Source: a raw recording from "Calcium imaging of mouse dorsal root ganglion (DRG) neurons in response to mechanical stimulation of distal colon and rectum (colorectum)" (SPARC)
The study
The authors image DRG still connected to the colorectum ex vivo, stimulate the gut mechanically (distension, mucosal shear) and then chemically, to characterise the colorectal sensory neurons and map where they lie.

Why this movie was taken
It is one of many recordings across ganglia, mice and stimuli, not chosen for its content and possibly uneventful. It shows an L6 DRG of a male mouse, 20.8 weeks, zymosan group. VGLUT2 sensory neurons express GCaMP6f (brighter when calcium rises); only a small share of a ganglion's neurons serve the colon. The stimulus, read from the file name, is fluid flow along the colorectal lining; onset times are not recorded. "Lyr2" may mean a second focal layer (unsure). Widefield; 175 frames over about 35 s (timing inferred from this mouse's other recordings), one kept in 12, so brief events can be missed. Scale unknown. Top: fluorescence, reduced in size. Bottom: same field aligned, each spot's rise over baseline relative to its surroundings (black none, white 4%), lightly smoothed. It hides field-wide changes; focus shifts, movement or drifting debris can light it up, and rings or crescents are probably dust.

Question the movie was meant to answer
Do any neurons in this ganglion change fluorescence during the recording, and if so where and when?

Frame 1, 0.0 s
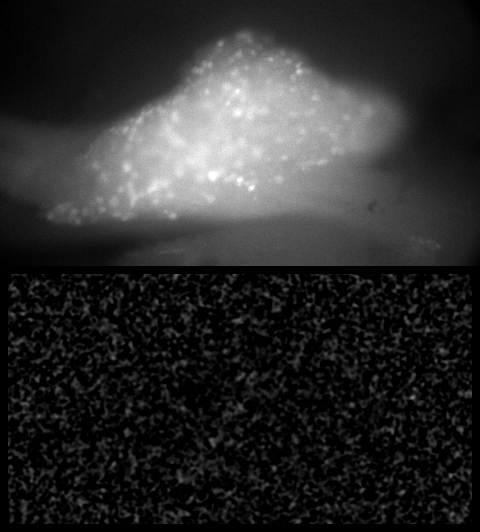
The L6 ganglion holds the cell bodies of sensory neurons, each with one axon that splits into a branch to the periphery and a branch to the spinal cord. Dozens of VGLUT2 neurons stand out as bright round somata, most sharply along the ganglion's margins, while deeper or out-of-focus cells merge into the central glow. Dimmer tissue continuing from the ganglion is probably nerve or root.

When fluid shears the colorectal lining, mechanosensitive endings in the wall should depolarise and fire. Spikes reaching the ganglion can invade the soma and open voltage-gated calcium channels, and calcium binding then brightens GCaMP6f; a single spike may give only a small signal. Few of these cells are expected to serve the colon, so a response should appear in scattered somata. Zymosan, a yeast-wall irritant, is used in other work to sensitise colorectal afferents, but one recording cannot show that effect.

At present no neuron shows a distinct calcium rise: the rise map has only faint speckle, equally present outside the ganglion, as expected of noise. The bright somata are therefore not necessarily active; their steady brightness probably reflects indicator content, resting calcium and depth. Whether flow has begun is unknown.

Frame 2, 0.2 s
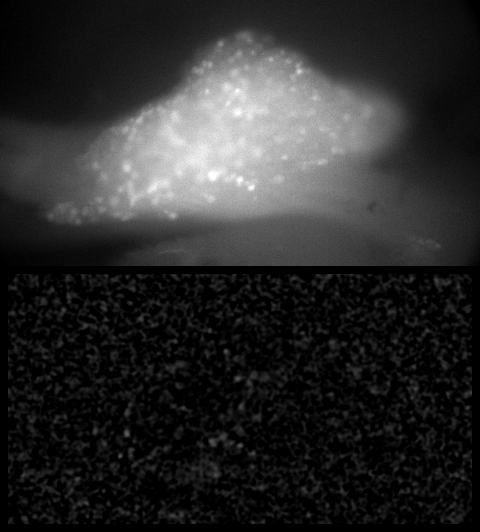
No neuron has yet produced a calcium rise that can be separated from the background, so the ganglion still looks close to rest. Very faint spots now sit on several somata that were already the brightest, including the small cluster along the lower margin and a cell toward the ganglion's tapered end. A diffuse patch beside that cluster is equally weak, and the fluorescence view shows no obvious brightening.

These spots match cell bodies, unlike the earlier speckle, but they are far below the map's 4% ceiling. Slight calcium entry after a few spikes could cause them. However, a faint, simultaneous change shared by the brightest cells is more simply explained by a slight change in focus or tissue position, because sharp, bright somata are the most sensitive to it. Colonic input would more probably pick out particular neurons regardless of their resting brightness. A real response should grow or persist in one soma while its neighbours stay flat.

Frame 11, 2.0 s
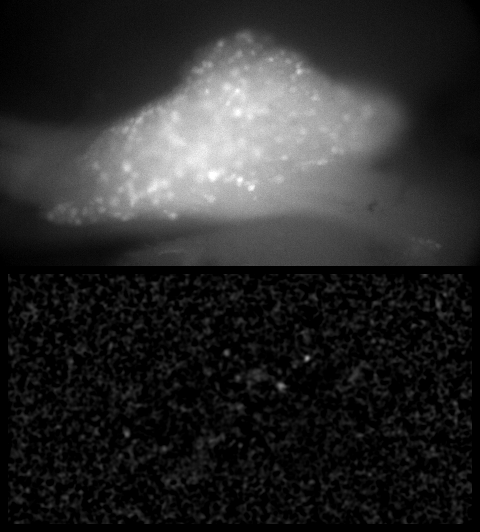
Two neurons in the half of the ganglion away from its tapered end are probably now taking up calcium, the first candidates for real responses. One soma-sized spot on the upper flank appears by 0.8 s, stays in place and strengthens. A second, slightly deeper within the ganglion, emerges faintly at about 1.4–1.6 s and is clear by 2.0 s.

Neither matches a conspicuously bright soma, and their staggered onsets while neighbours stay nearly flat argue against a shared focus shift. The lower-margin cluster has meanwhile faded, which supports reading its earlier glow as fluctuation or slight tissue movement.

A signal building over a second suggests repeated spikes adding calcium faster than the soma clears it. Both rises remain below 4%, though out-of-focus light probably dilutes the true change. Different onsets could reflect endings recruited at different times by flow, but with onset unknown, spontaneous firing is equally possible.

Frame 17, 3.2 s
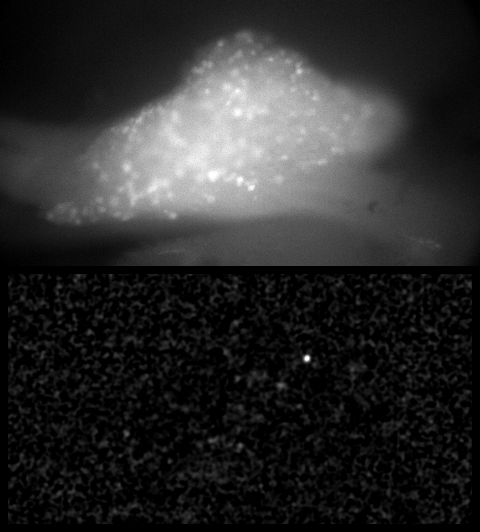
The upper-flank neuron is now the ganglion's one convincing responder, and it has loaded calcium in two steps. Its spot pauses at about half its present strength between roughly 1.2 and 1.8 s, climbs again from 2.0 s, is near the map's 4% ceiling by about 2.6–2.8 s and holds there. It stays round, soma-sized and fixed while adjacent tissue remains flat, which argues against movement or drifting debris.

GCaMP6f usually reports a brief burst with a faster rise and then a decline. A pause followed by a second climb without decay therefore suggests that firing quickened and then continued, with calcium entering the soma faster than pumps and buffers remove it. A sustained shear stimulus could drive such firing in a slowly adapting colonic ending, but ongoing spontaneous discharge would look the same.

The deeper candidate has slipped only slightly since 2.0 s and still holds a rise of nearly 2% in the same place. It is either a weakly firing neuron or an out-of-focus one. The lower-margin cells again show only weak glow.

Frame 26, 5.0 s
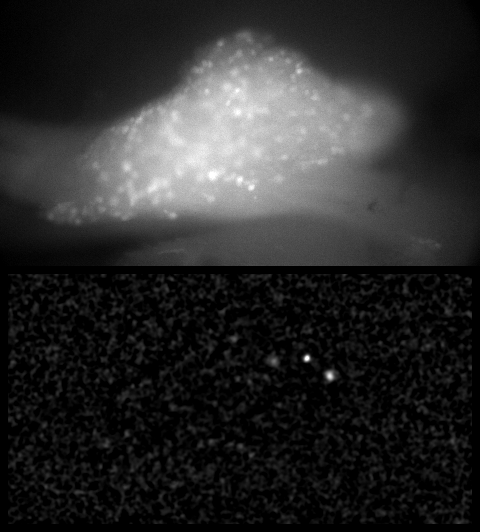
A second neuron has joined the first. It lies close by, slightly toward the ganglion's blunt end, and its calcium signal appears faintly at 3.6–3.8 s, then strengthens in place through 5.0 s while the tissue between the two stays flat. The climb fits a soma accumulating calcium over repeated spikes. Its broader, softer spot suggests a larger or slightly deeper cell blurred by scattered light.

The upper-flank neuron stays near the map's ceiling, so its calcium remains raised, probably by continued firing. The two onsets are about three seconds apart, which could reflect endings with different thresholds or positions along the flow path, or independent spontaneous discharge. Satellite glia can couple neighbouring DRG somata in other work, but two cells cannot show that here.

A diffuse patch on the other side of the first neuron emerges by 4.8 s and is still weak, so it is only a candidate. The deeper candidate has fallen back almost to background. It rose and fell over about three and a half seconds in one fixed, soma-sized place while the tissue lay still, so a short bout of weak firing is likelier than movement.

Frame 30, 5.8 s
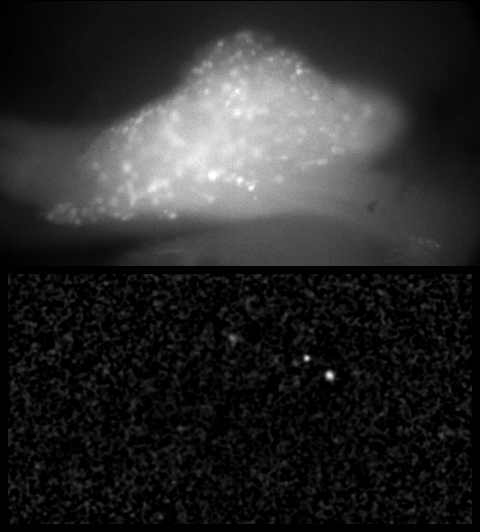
The upper-flank neuron has begun to recover. Its calcium signal leaves the map's ceiling after about 5.2 s and falls steadily through 5.8 s, though it remains well above background. Firing has probably slowed or stopped, so pumps and buffers now remove calcium faster than spikes admit it. The whole ganglion shifts very slightly from about 5.0 s and loses a little sharpness, which could contribute, but the second neuron, close by, stays strongly raised and in place.

If flow drives both cells, the first ending may be adapting while the later-recruited one still fires; separate spontaneous bursts would look the same. A common stimulus ending is less likely, although a larger soma could also clear calcium more slowly.

The diffuse patch peaks at about 5.0–5.4 s and weakens by 5.8 s, so it may have been a brief response in a deep, blurred cell, but remains unconfirmed. A weak spot below the ganglion's peak doubles in strength between about 4.8 and 5.4 s, just as the tissue shifts, so slight movement of an already visible soma may explain it.

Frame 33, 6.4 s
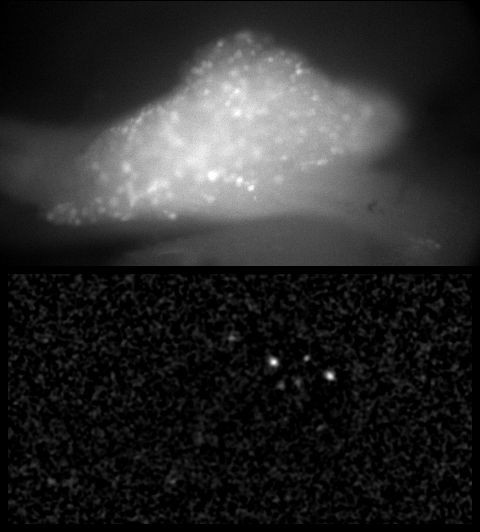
A third neuron is now firing strongly. Its soma lies on the tapered-end side of the first responder, a little deeper in the ganglion, exactly where the diffuse patch brightened at 4.8–5.4 s. That patch was therefore probably this cell's first, weak bout. The signal sinks again by 5.8 s, turns up at 6.0–6.2 s and is near the map's ceiling by 6.4 s. A rise in roughly half a second, steeper than the first cell's stepwise climb, suggests an abrupt switch to high-frequency spiking that lets in calcium much faster than it can be cleared. The tissue is still settling from its small shift, but movement alone would not raise one soma this far.

Meanwhile the first neuron keeps recovering, while the second stays strongly raised. These opposite courses argue for separate firing histories rather than tissue movement. Flow could be recruiting endings in sequence, but spontaneous bursts remain possible.

Two faint spots deeper in the same region strengthen alongside the third cell. The one just beneath it is the deeper candidate of 2.0 s, now in a second bout of about the same size, which makes a weakly firing neuron more likely. The other is more blurred and remains a candidate. The spot below the peak has not grown.

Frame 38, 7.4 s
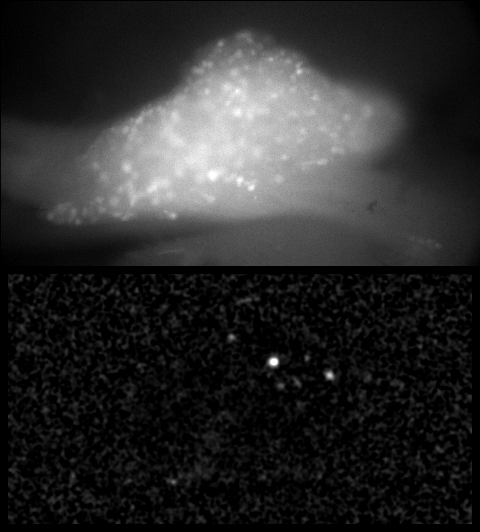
The third neuron's calcium is still high, so its activity is more than a brief burst. Its soma signal reaches the map's ceiling by 6.6 s and stays there through 7.4 s, and in the fluorescence itself the cell goes on brightening to about 7% above rest. Continued spiking probably sustains it.

The second neuron has begun to ease: its signal slips by about a fifth from its highest level, which suggests that its firing has slowed a little and extrusion now slightly exceeds entry. The first has fallen to about a third of its peak. Activity has therefore passed between nearby somata with overlap, as successive recruitment and adaptation under flow or independent bursts could each produce.

The spot below the peak stays level and compact through 7.4 s. A weak real response is possible, but it appeared with the tissue shift, so it remains doubtful. The two deeper candidates persist without growing. A faint spot toward the blunt end is new and unconfirmed; a streak along the peak's edge more likely reflects slight tissue movement.

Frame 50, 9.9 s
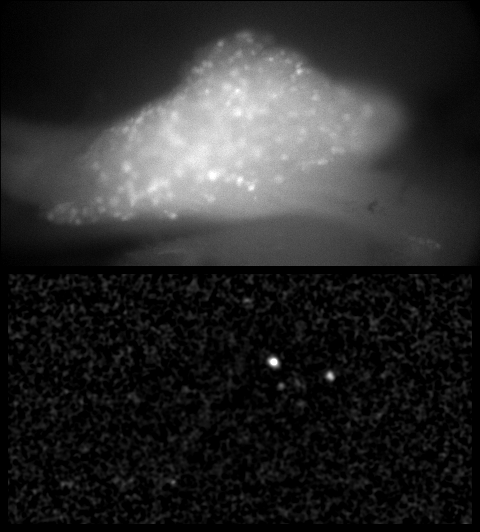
The third neuron is holding a high calcium load: its soma stays at the map's ceiling throughout, now about 3.3 s since it got there, and the fluorescence itself stays near 7% above rest without decaying. A brief burst would have begun to clear by now, as the first neuron's signal did within about 3 s, so continued firing is likely, with calcium entry and extrusion nearly balanced.

The second neuron's recovery has stalled. Its signal dips slightly until about 9.1 s, then returns to much the same moderate level by 9.9 s, which suggests that low-rate spiking roughly balances extrusion. Renewed firing is possible, but the rebound is too small to claim. The first neuron is now indistinguishable from background.

The spot below the peak fades over about two seconds. The deeper cell just beneath the third neuron sinks by about 8.4 s and returns compactly by 9.9 s, its third rise in the same place at intervals of roughly four seconds. That pattern suits a dim neuron firing in short, repeated bouts. A diffuse glow near the lower margin comes and goes by 8.6 s while the whole field brightens slightly, more like tissue or focus shift than neuronal calcium.

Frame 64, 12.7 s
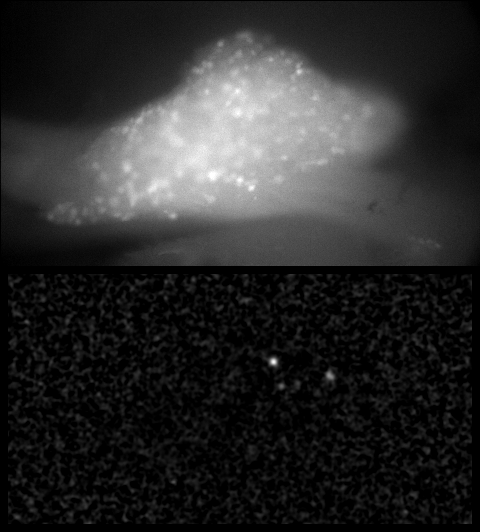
The third neuron has started to recover. On the map its soma stays clipped until about 11.5 s, but the fluorescence itself has been falling since about 9.7 s, from roughly 7% to 4% above rest by 12.1 s, and steadies briefly there. Calcium extrusion now exceeds entry, yet the loss is slow: the first neuron cleared about two-thirds of its signal in some two and a half seconds. Firing has probably slowed rather than stopped. A large load draining through slow pumps or mitochondrial release could look similar, though the brief halt near 12.5 s favours remaining spikes.

The second neuron holds its slight rebound until about 11 s, then also drifts down. Two cells falling together could mean fading drive or adaptation under steady flow, but independent bursts winding down fit equally well.

No new strongly active neuron is recruited, and the first stays at background. The deeper cell beneath the third neuron fades at about 11.5 s and returns by 12.7 s, continuing its separate bouts while both larger signals decline. Its more blurred neighbour holds a faint, steady rise, too weak to interpret.

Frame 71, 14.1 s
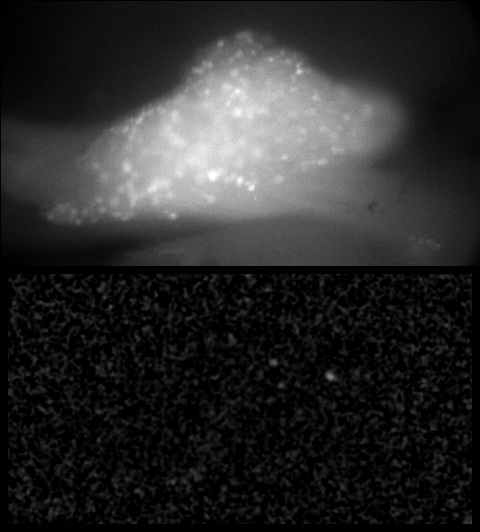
The third neuron has probably stopped firing, or nearly so, and is now clearing its calcium. Its soma signal falls from near 4% at 12.7 s to about half that by 13.3 s, then lingers with slower loss. Spiking that first tapered over about three seconds and then largely ceased fits this two-stage decline; the residue could be slow final extrusion or sparse spikes.

The second neuron pauses in its decline at about 13.3 s, then sinks a little further by 14.1 s. Its signal remains well above background, so low-rate firing probably still offsets part of the extrusion. With both cells losing calcium over the same seconds, a shared fading drive remains possible, as do separate bursts that happen to wind down together.

The deeper cell beneath the third neuron stays raised at about 12.9–13.9 s, its fourth bout, while its more blurred neighbour fades. Weak glow reappears below the ganglion's peak from 13.7 s, but is too faint to call a response.

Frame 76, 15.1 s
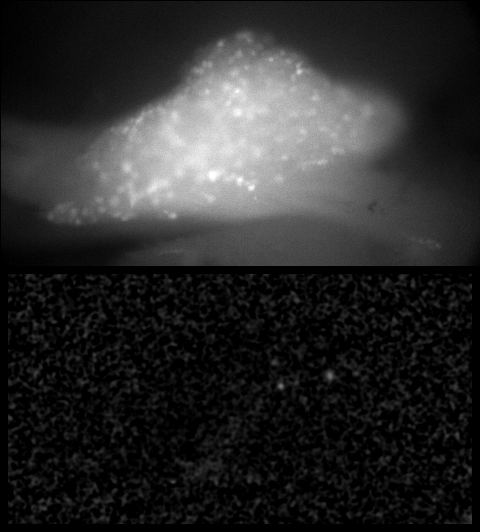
The dim soma just beneath the third neuron has fired again. Its signal sinks toward background at 14.3–14.5 s, returns in the same place at 14.7 s and is compact and clearly brighter by 14.9–15.1 s. A rise within about 0.4 s suits a few closely spaced spikes, and because the third neuron is fading at the same time, this is not its blurred light. It is the fifth such rise at one fixed, soma-sized spot, after those near 2.0, 6.4, 10.1 and 12.9 s. That makes this a probable fourth active cell, which fires in short bouts rather than one long discharge.

The third neuron has lost most of its residue, down to about 1%, and is still drifting toward background, which suits slow final extrusion. The second neuron slips a little, then holds at a moderate level.

A broad glow toward the lower margin flickers on at 14.3 s and again by 14.9–15.1 s. Like the one at 8.6 s, it lacks a soma's outline, so slight tissue or focus movement is likelier than neuronal calcium.

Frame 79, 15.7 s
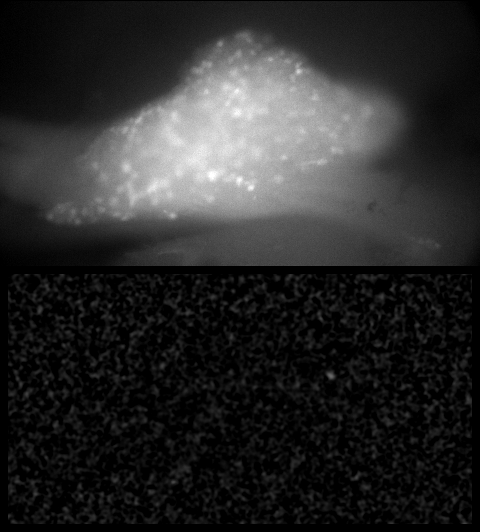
Only the second neuron still holds a clear calcium signal. It stays at a moderate level through 15.3 s and slips slightly by 15.7 s, so sparse firing or slow clearance probably keeps its calcium raised, some ten seconds after it became strongly active. The third neuron's residue is now close to the noise, so its recovery is almost complete.

The dim soma beneath it weakens by 15.3 s and is near background by 15.5 s. A rise and fall of about 0.4 s each could be a few spikes followed by quick clearance, plausible for GCaMP6f. The broad glow toward the lower margin fades over the same half second, but across the recording so far the two have not risen and fallen together, so a shared tissue shift is a poor explanation for this cell. It remains a probable fourth active neuron, weakly driven or out of focus. No new neuron is recruited, and the ganglion is quieting.

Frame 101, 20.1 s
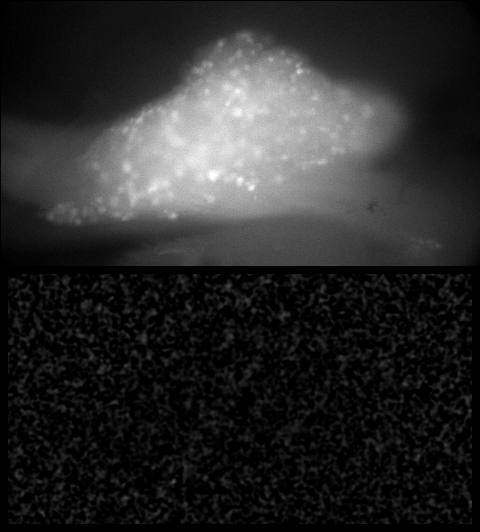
The second neuron has finished its response, leaving no neuron in the ganglion with a clear calcium rise. Its signal, already sinking since about 11 s, drops from moderate at 15.7 s to weak by 16.5 s and dwindles into background by about 18 s, some 14 s after it first appeared. The long, nearly continuous decline suggests firing that thinned out until extrusion won, rather than one abrupt stop; slow clearance alone cannot be excluded.

The dim soma beneath the third cell is the last to act. It brightens again at 17.5–18.1 s, its sixth and slightly weaker bout, lingers near 1% to about 18.9 s and is silent by 19.9 s. Its bouts had been coming every two to four seconds, so this end is a real change in its behaviour. The faint residue of the third neuron also disappears by about 18 s.

The three strong responders and this weak cell therefore went quiet within the same ten or eleven seconds. Endings adapting at different rates, or flow weakening or ceasing, could explain this; so could independent bursts that happened to end.

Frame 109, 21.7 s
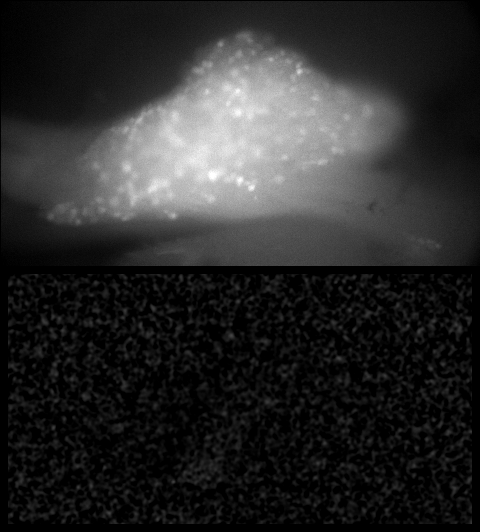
The ganglion stays quiet: none of the three responders regains calcium, the dim soma beneath the third cell makes no further bout, and no new soma shows a distinct rise. For more than three seconds since the second neuron's signal was lost, none of them has visibly resumed strong firing. That fits discrete bouts of activity rather than constant discharge, but does not show whether flow has stopped or the endings have adapted.

The one change is a broad, weak glow that gathers from about 20.7 s near the bright lower-margin cells and by 21.7 s reaches toward the ganglion's middle. It crosses many cells and fills no soma, and it returns to much the same region as the earlier transient glows. A slight change in tissue height or focus, altering the blurred light from the thick centre, therefore remains likelier than neurons firing together. Weak calcium entry in deep, blurred cells or their axons cannot be excluded.

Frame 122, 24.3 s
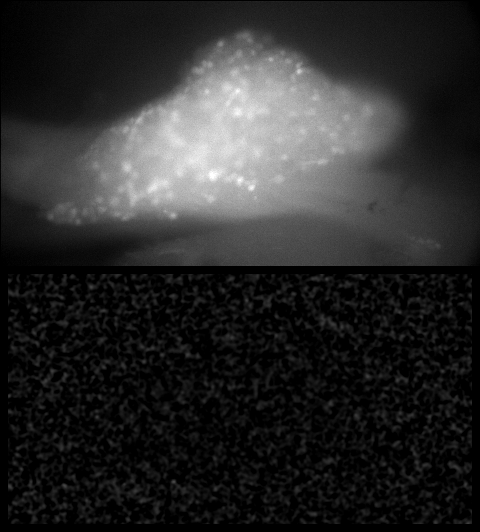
The ganglion remains quiet: none of the earlier responders regains calcium and no soma shows a convincing new rise, about six seconds after the second neuron's signal was lost. If flow continues, its endings are either adapted or firing too little to load their somata visibly.

The broad glow from the lower margin toward the ganglion's middle persists to 23.9 s, never resolves into cells, and is gone by 24.3–24.5 s. Many neurons are unlikely to clear calcium together within half a second, given that the first and third cells needed several seconds. The whole field brightens slightly while the glow lasts and dims as it vanishes, and a faint streak appears along the flank between peak and blunt end, all of which favours a small tissue or focus shift.

A tiny weak spot on an already bright lower-margin soma is visible again, looking briefly streak-like at 23.9 s. It has stayed faintly raised since the tissue shifted at about 5–6 s, so a slight displacement of that sharp cell is likelier than firing.

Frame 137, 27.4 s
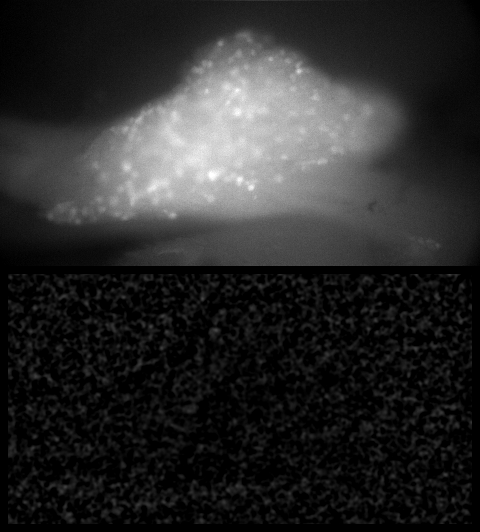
A small spot just below the ganglion's peak, on the flank toward the tapered end, has possibly taken up a little calcium, ending a quiet spell of several seconds. It emerges at about 24.5–24.9 s, climbs steadily to its brightest near 26.3 s and fades to a faint remnant by 27.0–27.4 s, staying in one place and well below 4% throughout.

A slow climb of nearly two seconds followed by a fall within one would suit a few scattered spikes, each adding calcium before the last was cleared. However, it starts just as the whole ganglion dims and loses a little sharpness, and it sits in a dark gap between crisp marginal somata, where a small shift can let in a neighbour's light. No other place on the ganglion brightens as much at that moment, which keeps a real, dim neuron possible. The spot seen below the peak at 5.8–7.4 s lies more than two soma-widths away and is not this one; that place glimmers briefly at 27.0 s, as the tissue shifts again.

The three earlier responders remain at background, about nine seconds after the last went quiet, so whatever changed here did not visibly re-engage them.

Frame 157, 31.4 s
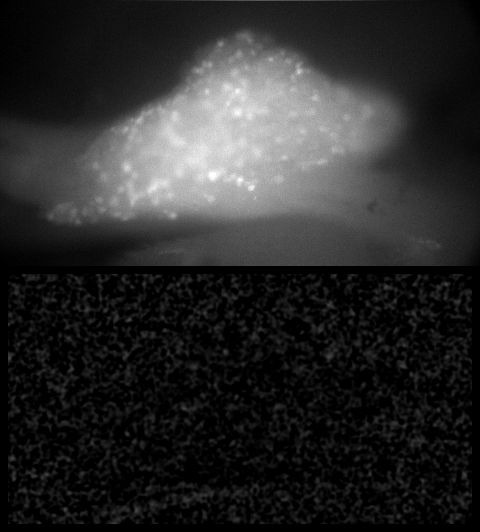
The small spot below the peak, toward the tapered end, brightens again, which makes weak firing there somewhat more likely. From the faint remnant at 27.4 s, its signal strengthens in the same place by 28.0 s, is brightest around 29.0 s and falls to a faint level by about 30 s, still not quite to its original background. The ganglion is sliding smoothly back by a small fraction of a soma's width during this time, and that steady drift would not readily produce a separate rise and fall. A few spikes at low rate, with calcium adding up over more than a second and then clearing, would. Spontaneous activity or weak drive from the colon would look the same, and because the signal first appeared with a tissue shift, it remains only a possible neuron.

A faint band along the tissue edge beneath the ganglion, present from 28.0 s, crosses no row of somata and fits the same slight drift.

A very weak glow on the flank toward the blunt end holds its place from 30.0 s to 31.4 s. It lies near the earlier responders, but is too faint to show renewed firing. The three earlier responders otherwise stay quiet.

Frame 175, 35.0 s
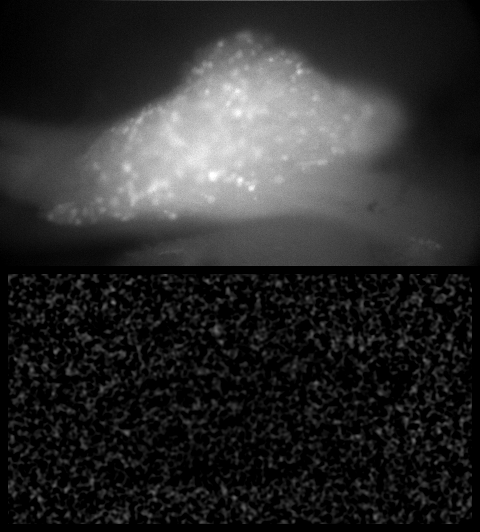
The ganglion ends the recording quiet. None of the three responders shows a renewed clear rise, about 17 s after the last fell silent. The first and third both glimmer below 1% at about 33.2–33.8 s; because they do so together and so weakly, slight tissue movement is as likely as a few spikes. The weak glow on the flank toward the blunt end fades and shifts without settling on a soma. The stronger speckle at 35.0 s extends equally beyond the tissue, so it is noise rather than neurons becoming active together.

The small spot below the peak creeps up again from about 32 s and is faintly visible at 34.4–35.0 s. Such a slow climb, while the ganglion is still drifting, is ambiguous between sparse firing and movement. The band beneath the ganglion persists until 34.4 s without resolving into somata, still favouring slight movement.

Overall, three neurons within one region showed clear, staggered calcium rises during the first 18 s, and a weaker fourth beneath the third probably fired in six short bouts until about 19 s. A small spot below the peak possibly fired after about 24.5 s. Such sparse activity fits the few colonic neurons expected here, but without flow timing or a repeated stimulus, spontaneous firing cannot be excluded.

